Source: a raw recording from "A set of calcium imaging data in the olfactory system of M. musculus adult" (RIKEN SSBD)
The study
Two-photon calcium imaging in the adult mouse olfactory system, covering sensory neuron cell bodies, their axon terminals in olfactory bulb glomeruli, and mitral/tufted cell dendrites and cell bodies. The experiments compare activity during nasal airflow (natural breathing, artificial sniffing or continuous flow) and during odors.

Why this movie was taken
It is one of a series of short scans of the dorsal bulb, recording ongoing activity in mitral/tufted cell dendrites in glomeruli of an anesthetized mouse. The indicator is GCaMP3 (brighter when calcium rises). No odor is listed; sniff times and airflow condition are unknown, and its place in the series is unsure. Both panels show the same 509 x 56 µm strip, 0.66 µm per displayed pixel (enlarged 3x). Top: fluorescence in gray, fixed contrast, lightly smoothed. Bottom: dF/F against the whole-movie mean, 5 µm blur: black no change, red +12%, yellow +32%, white +60% or more, blue -10%, cyan -20%. Constant brightness therefore reads as black, and noise in dim areas can give color. 120 frames, 0.061 s apart, 0.0 to 7.3 s. No motion or bleaching correction; detector offset not subtracted. No structure is labeled.

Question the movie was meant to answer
Without a listed odor, does fluorescence in this strip change over time, and if so where, and with any regular timing?

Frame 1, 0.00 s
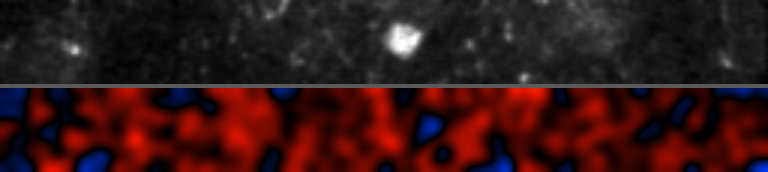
Mitral and tufted cells are the output neurons of the olfactory bulb. Each sends an apical dendrite into usually one glomerulus, where its tuft receives glutamate from sensory axons sharing one odorant receptor; periglomerular and other local interneurons shape that input. When the dendrites depolarize, calcium enters through voltage-gated channels and NMDA receptors, and GCaMP3 brightens, then decays over hundreds of milliseconds. From other work, airflow alone can drive this circuit, because some sensory neurons respond to mechanical pressure and inhalation packages their input into bursts. With no odor listed, the scan asks whether dendrites are active anyway, and whether in a rhythm.

Here the strip probably crosses glomerular neuropil: faint hazy patches and small bright spots fit tufts and dendrites cut in cross-section. One compact body, roughly 20 µm across, is far brighter. That is at the top of the 10 to 20 µm reported for tufted-cell somata [PMC11881907], so it may be a large tufted-cell soma or an indicator-overfilled cell, and its brightness alone does not show that it is firing.

Most of the strip sits a few percent above its own movie mean, in patches that follow no clear glomerular outline. The bright body is raised about as much, though one of its flanks is low. That could be shared calcium elevation, but early bleaching or noise in dim tissue would look similar, so one frame cannot establish activity.

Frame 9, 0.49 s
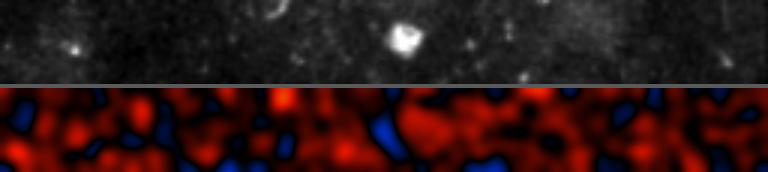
The dendrites across the strip show no coordinated calcium rise in this half second, which would span roughly one breath in an anesthetized mouse. Individual patches of neuropil gain and lose signal between neighbouring frames without holding a glomerular outline, so most of this is noise on a tissue-wide level still modestly above the movie mean.

One place behaves differently. The curved process cut off at the edge of the strip, probably a dendrite, goes from below its mean at the start to roughly 15-20% above it, and it stays raised from about 0.31 s to now. Calcium entry into that dendrite could build and persist this way. However, a small tissue shift could also bring more of the process into view: the dip beside the bright body has moved from one flank to the other, as expected if the brain moves slightly with breathing or pulse. I would call it a candidate event, not yet a response.

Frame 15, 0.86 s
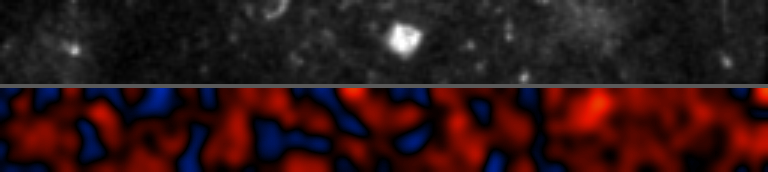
The glomerular neuropil still shows no shared calcium wave. A dim stretch of tissue falls below its mean at 0.55 s and is back above it one frame later. That fall and recovery is too fast for GCaMP3, whose signal takes hundreds of milliseconds to decay, so noise or a brief tissue movement explains it better than dendritic activity.

The curved process, probably a dendrite, is most raised from 0.43 to 0.61 s, by about 12% on average, and is still roughly 6% above its mean now. A climb over a few hundred milliseconds followed by a slow decline would suit a small calcium transient, with GCaMP3 fading as calcium is cleared, but slow tissue drift could produce the same course because the edge of the strip cuts the process.

A new candidate is the broad hazy patch beyond the bright body, which may be a dendritic tuft within a glomerulus. It is patchily raised at 0.80 s and now averages roughly 8% above its mean, about 15% at its brightest, with weaker elevation in neighbouring tissue. Shared input to the tuft could do this, but only persistence would separate it from flicker. No rhythm can be read yet.

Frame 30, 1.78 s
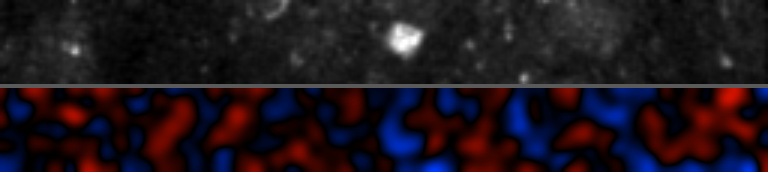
The dendritic tuft in the hazy patch beyond the bright body now shows the best candidate for a calcium transient. Its elevation persists and spreads across much of the patch, averaging about 9% at 0.98 s, then returns close to its mean by 1.17 s and stays below it from 1.23 to 1.72 s, by about 7% on average at 1.53 s. The change follows the patch's hazy outline, unlike the earlier flicker. The fall from the peak takes only about 0.2 s, somewhat quick for GCaMP3. The trough need not mean inhibition: if this tuft is active later, its resting level lies below the whole-movie mean.

The strip as a whole drops from above its mean to about level between 1.04 and 1.23 s, and this shared loss adds to the tuft's fall. After that, neighbouring tissue stays within about 1% of its mean while the tuft lies well below, so the trough is mostly local. By 1.78 s the patch has nearly regained its mean, so steady bleaching cannot explain it. The bright body also dips by about 5% at 1.53 s, so movement in depth remains possible, although the small bright spots hold their positions.

The curved process, probably a dendrite, is still roughly 10% raised at 0.98 s and 8% at 1.16 s, and reaches its mean by about 1.6 s. Its course, over a second long, is the slowest local change so far. One rise and fall at each site does not establish a rhythm.

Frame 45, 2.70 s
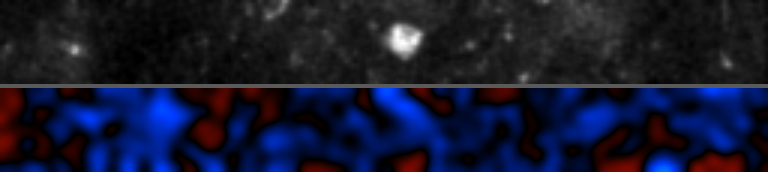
The dendrites show no clear glomerulus-specific calcium transient here. Instead, tissue across much of the strip swings together: it is weakly above its mean around 2.09 to 2.21 s, is mixed at 2.39 s, and is mostly below by 2.58 to 2.70 s. Shared breath-paced input to many glomeruli could do this, but the dip is deepest in the darkest tissue, where few labelled dendrites lie.

That dark stretch, between the small bright spot at the far end and the curved process, has a timing of its own. It dips at 1.96, 2.33 and 2.70 s and recovers in between, and its earlier dips at 0.55, 0.92 and 1.23 s fit the same spacing of about 0.37 s. A cycle near 2.7 per second is within the 2 to 4 Hz breathing of anesthetized rodents [PMC7378796], so breathing may move this tissue or change the light reaching it. The recoveries are too fast for GCaMP3 in labelled dendrites to be the simplest cause.

The bright body is about 5% below its mean from 2.57 to 2.70 s, most strongly along one flank, so a small tissue shift may accompany the dip.

The hazy patch, probably a dendritic tuft, is modestly raised at 2.21 s and dips by 2.39 s, together with neighbouring tissue. This weakens the earlier case for a tuft-specific transient.

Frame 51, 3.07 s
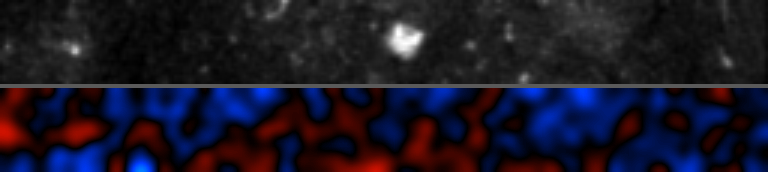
The dendrites end the broad dip almost at once, which argues against slow calcium decay and renewed input as its main cause. Much of the strip returns near or above its mean by 2.76 to 2.82 s, then breaks into mixed patches from 2.88 s. A shared burst of sensory input could lift GCaMP3 this quickly, but its signal should then outlast a few frames. The darkest tissue is above its mean at 2.82 to 2.88 s and below it from 2.94 to 3.07 s. This is too fast for the indicator, but it is not random: it is the next turn of the cycle of about 0.37 s seen there before. Breathing-linked movement fits that timing better than dendritic calcium. The dip flanking the bright body also disappears by 2.76 s, as expected if a small tissue shift reversed.

The hazy patch, probably a dendritic tuft, produces no transient: it is low at 2.76 s, close to its mean at 2.82 to 2.88 s, and mostly below its mean now. It does not clearly follow the cycle of the dark tissue. Weak, shared activity could still be hidden beneath this flicker.

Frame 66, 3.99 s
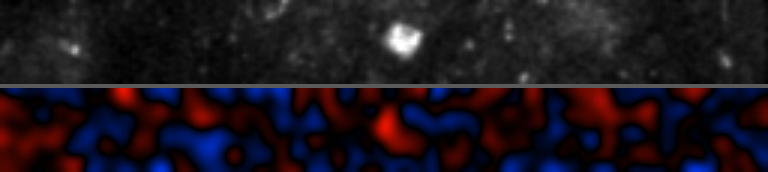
The dendritic tuft in the hazy patch beyond the bright body gives the movie's clearest candidate calcium transient so far, as two rises. It climbs from below its mean at 3.07 s to about 7% above it at 3.31 s, falls to near its mean by 3.37 to 3.43 s, then brightens again from 3.49 s. It peaks at 3.62 s, roughly 14% above its mean across the patch and nearly 30% at its brightest, stays about 10% up through 3.74 s, and remains about 3% raised to 3.99 s. A burst of sensory input could open calcium channels together across the tuft. The decline from the second peak, with a time constant of roughly 0.3 s, suits GCaMP3, although the end of the first rise is too abrupt for the indicator alone.

Other tissue rises by only about 2% at the peak, so a shared change is a small part of it. The bright body's paired flank changes, a sign of sideways shift, appear around 3.99 s but not at the peak, and the body does not brighten with the tuft. Lateral movement is therefore a poor explanation, though local movement in depth remains possible.

This revives the tuft-specific reading. The two peaks are 0.31 s apart, close to the cycle of the dark tissue, so two successive breaths could have driven them. The tuft's earlier clear rise came about 2.6 s before, with only a weak one between, so the tuft itself shows no established rhythm.

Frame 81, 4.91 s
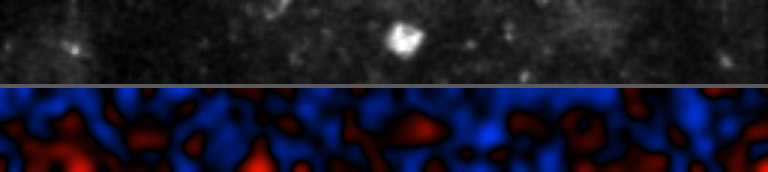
The dendrites show no new strong glomerular transient. Instead, tissue across much of the strip sits mildly below its mean from 4.05 s to now, broken by a mixed moment at 4.47 to 4.60 s. Falling resting calcium after earlier activity could do this, but the dimming includes the darkest tissue and the strip began above its mean, so slow bleaching or a small drift in depth explains it at least as well. The dark stretch keeps its own cycle, lowest around 4.05 to 4.17, 4.41 and 4.78 to 4.84 s with recoveries between.

The hazy patch, probably a dendritic tuft, is near or below its mean by 4.17 to 4.29 s. It rises weakly, by 2 to 3%, at 4.47 to 4.54 s, but the bright body is about 4% raised then and other tissue also recovers, so a shared shift explains this as well as input to the tuft.

The bright body's raised flank switches sides between 3.99 and 4.17 s, and again between 4.78 and 4.91 s, so sideways tissue movement, possibly from breathing or pulse, continues. The neuropil around the small bright spot at the far end, opposite the tuft, stays patchily raised more often than elsewhere, but its patches shift, so local activity there is only a guess.

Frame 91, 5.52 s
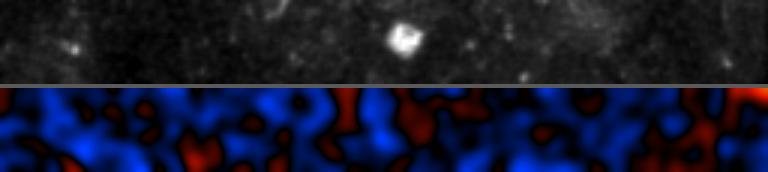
The dendritic tuft in the hazy patch beyond the bright body probably has another small calcium transient. It is raised from 4.97 s, peaks at 5.09 s at roughly 5 to 6% above its mean across the patch and about 10% at its brightest, stays about 3% raised through 5.21 s, and is below its mean by 5.27 s. At 5.21 s most other tissue is already below its mean, so shared brightening or bleaching explains this poorly. A brief burst of sensory input, followed by calcium clearance, fits better, though the last fall takes a single frame, which is too quick for GCaMP3 alone, so noise or movement in depth must contribute.

This rise is less than half the size of the one at 3.62 s. The tuft's rises at 2.21, 3.31, 3.62 and 5.09 s, with a doubtful one near 4.5 s, are unevenly spaced and unequal in size. They fit intermittent input better than a steady beat of about one second, although a tuft that responds on only some breaths could look like this.

The dark stretch is low from 5.15 to 5.33 s and recovers by 5.39 s, another turn of its faster cycle. The bright body's flanks still trade brightness, so sideways movement continues.

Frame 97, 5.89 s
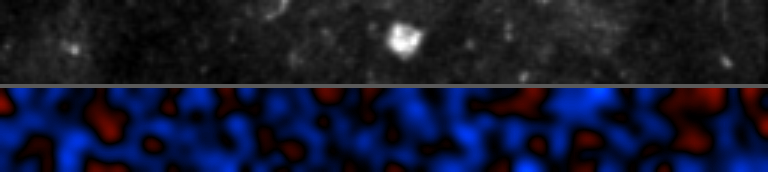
The neuropil at the end of the strip beyond the tuft, beside a small bright spot and a thin process that may be a dendrite, now gives a candidate calcium rise. It is raised at the very edge at 5.52 s, reaches about 4% above its mean over the whole end of the strip at 5.58 s, more in its brightest parts, and is back near its mean by 5.70 s except at the extreme edge, while most other tissue sits mildly below. A quick rise and a fall within about 0.15 s is longer than one-frame flicker but short for GCaMP3 after a burst of input. The tissue is dim and the raised patches change shape, so noise or local drift could account for it.

The dendritic tuft in the hazy patch stays mixed or below its mean, with only small raised spots along its border, as expected without new input.

The bright body's flanks reverse again between 5.52 and 5.58 s, and the whole body dims by about 5% at 5.70 s before recovering, so tissue movement persists.

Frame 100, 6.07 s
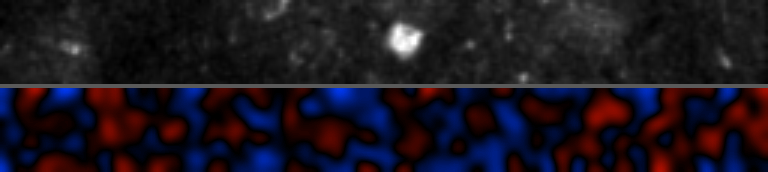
The dendritic tuft in the hazy patch moves from mostly below its mean at 5.89 s to patchily raised, without yet showing a convincing calcium transient. Parts of it are roughly 10% above the mean at 5.95 s, less at 6.01 s, and similarly raised again at 6.07 s, but the patch as a whole averages only 0 to 2% above its mean. A new burst of input could be beginning, but tissue across the strip also goes from mostly below its mean to mixed, so a shared shift or noise explains this as well.

The neuropil beyond the tuft brightens at 5.95 s, falls largely below its mean at 6.01 s and is mixed at 6.07 s; only its extreme edge stays raised. That reversal is too fast for GCaMP3 and weakens the calcium rise I proposed there.

The bright body's paired flank change at 6.01 s, largely gone by 6.07 s, again fits brief sideways movement rather than firing.

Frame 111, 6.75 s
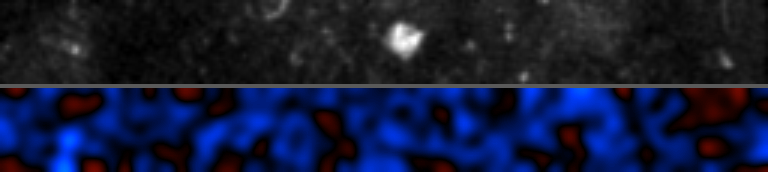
The dendritic tuft in the hazy patch shows no calcium rise above the flicker. It is raised only in part at 6.32 s, mostly below its mean at 6.38 s and patchily raised again at 6.50 s, when dark tissue elsewhere rises more. Such reversals are too fast for GCaMP3, so noise could hide a small burst but one cannot be claimed.

The dark tissue's rises at 6.13 and 6.50 s are again about 0.37 s apart, so that part of the flicker is its continuing cycle rather than chance. The tuft does not follow it clearly.

By 6.75 s most of the strip, including the tuft and the darkest tissue, lies below its mean. Bleaching or a change in depth explains this better than many dendrites losing calcium together. The bright body is also about 5% low from 6.63 to 6.75 s, which favours a depth change. Neuropil at the end beyond the tuft keeps some raised patches, but they come and go.

The bright body's surround brightens at 6.20 s and one flank dims at 6.63 s, suggesting continued movement rather than firing.

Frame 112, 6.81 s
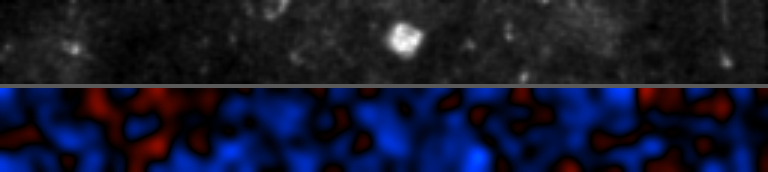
The dendritic tuft in the hazy patch is still quiet: most of it stays below its mean, slightly less deeply than at 6.75 s, with small raised spots only at its border.

Tissue near the small bright spot at the opposite end, on the side toward the curved process, brightens within one frame to roughly 10 to 15% above its mean in patches while most of the strip stays low. This is the dark stretch, and the upswing comes where its cycle of about 0.37 s predicts, after the rises at 6.13 and 6.50 s. Local calcium entry could rise this fast, but in tissue with so few labelled dendrites a breathing-linked movement is the more likely cause. The neuropil beyond the tuft also remains patchily raised, though its patches have again moved.

The bright body changes from an angular to a rounder outline without brightening as a whole, which fits slight tissue movement better than firing. The continuing broad dimness still points to bleaching or drift in depth.

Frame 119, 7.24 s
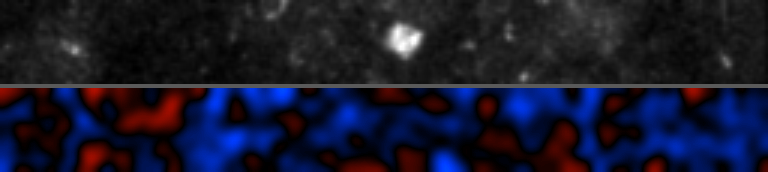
The dendritic tuft in the hazy patch shows no further clear calcium transient. Only its side toward the bright body is mildly raised, at 6.87 and 6.99 s, and most of the tuft is below its mean at 7.18 s. More than two seconds have passed since its small rise at 5.09 s. Weak bursts may be hidden in noise, but the tuft shows no regular input.

The dark stretch near the small bright spot at the opposite end stays raised through 6.87 s, fades by 6.99 s and brightens again from 7.18 to 7.24 s. The patches change shape, but the timing is again close to one cycle of about 0.37 s, so this is the same repeating swing and not isolated flicker. A rhythm that holds its period this long fits breathing. Whether it acts through tissue movement or through weak calcium in unfocused dendrites above or below, the scan cannot tell.

Neuropil beyond the tuft, patchily raised at 6.87 s, is mostly below its mean by 7.24 s, so no sustained activity is established there. Most tissue still sits slightly low, consistent with bleaching or drift in depth.

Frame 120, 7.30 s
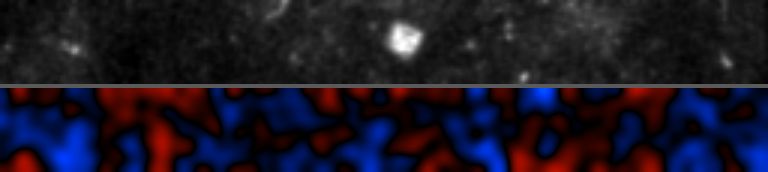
The dendritic tuft in the hazy patch goes from mostly below its mean to patchily raised in this last frame. A new burst of calcium entry could begin this way, but the raised area also runs through the dimmer tissue below the tuft, and tissue elsewhere moves back toward its mean just as quickly. One frame, with none after it, cannot separate a burst from flicker.

The dark stretch between the small bright spot at the opposite end and the curved process is still raised, in reshaped patches, on the high side of its cycle, while tissue around the spot itself is mostly low. The bright body keeps its overall brightness, so it gives no sign of firing.

Fluorescence in this strip does fluctuate. The tuft's rises near 3.31 to 3.62 s, and more weakly at 0.98 and 5.09 s, are its best candidates for dendritic activity without a listed odor, and they are irregular. The regular timing lies elsewhere: the dark stretch swings about 2.8 times a second throughout the scan, at a rate expected of breathing, without showing that its source is dendritic calcium.

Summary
Mitral and tufted cells receive sensory-axon input in glomeruli through their dendritic tufts. Depolarization admits calcium and brightens GCaMP3, which fades over hundreds of milliseconds. From other work, airflow alone can drive this circuit.

In this strip, the neuropil produced no large, sustained response. A curved process, probably a dendrite, rose by about 12% around 0.43 to 0.61 s and declined to its mean only by about 1.6 s. A hazy patch, probably a tuft, averaged 8 to 9% above its mean at 0.86 to 0.98 s and lay below it from 1.23 to 1.72 s. It rose about 7% at 3.31 s, then about 14% at 3.62 s (nearly 30% at its brightest), fading with a time constant near 0.3 s, and rose 5 to 6% at 5.09 s.

The darkest stretch, between the small bright spot at the far end and the curved process, swung about 2.8 times a second through the whole scan. Most tissue began above its mean, dropped around 1.0 to 1.2 s and later sat slightly below, as bleaching or depth drift would produce. The bright body varied by only about 6% while its flanks traded signal, which fits tissue movement of about half a micrometer better than firing.

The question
Yes, in part. Fluorescence changes over time. The best candidate site for dendritic activity is the hazy patch beyond the bright body, at 3.31 to 3.62 s and more weakly at 0.98 and 5.09 s; at 3.62 s its rise is several times that of neighbouring tissue. Those rises are irregular. Regular timing is present elsewhere: the dark stretch cycles at about 2.8 Hz in both halves of the scan, within the 2 to 4 Hz breathing of anesthetized rodents [PMC7378796]. The tuft carries at most a weak hint of the same rate. Three other scans of the series show a stronger rhythm near 2.9 Hz over much more of the field. Without airflow times, neither the rhythm nor the tuft's rises can be tied to sniffing, and in tissue with few labelled dendrites the rhythm may be movement and not calcium.

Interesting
1. The hazy patch rose far more than its surroundings at 3.62 s. One glomerulus may receive spontaneous or airflow-driven input that its neighbours lack, perhaps on only some breaths: its peaks at 3.31 and 3.62 s are about one cycle of the 2.8 Hz rhythm apart. Confidence is moderate that the rise is local, low for its cause. Averaging many scans on recorded sniffs, with airflow stopped or the nostril blocked, would test this.

2. The 2.8 Hz swing is clearest where the tissue is darkest. Breathing could move a shadowing structure such as a vessel, or diffuse calcium in unfocused dendrites could follow each inhalation. I am fairly sure of the rhythm, but unsure of its source. Recording respiration alongside a calcium-insensitive second fluorophore would separate the two.

3. The bright body and the tissue on one side of it shifted sideways at about 3.8 Hz, a different rate from the brightness swing. The pulse is one possible cause, but this is a guess; a heartbeat recording would test it. The body itself, about 20 µm across, could be a quiet soma with high resting calcium or an indicator-overfilled, unhealthy cell. A depth stack, a check for indicator in the nucleus, and odor or current stimulation would help.

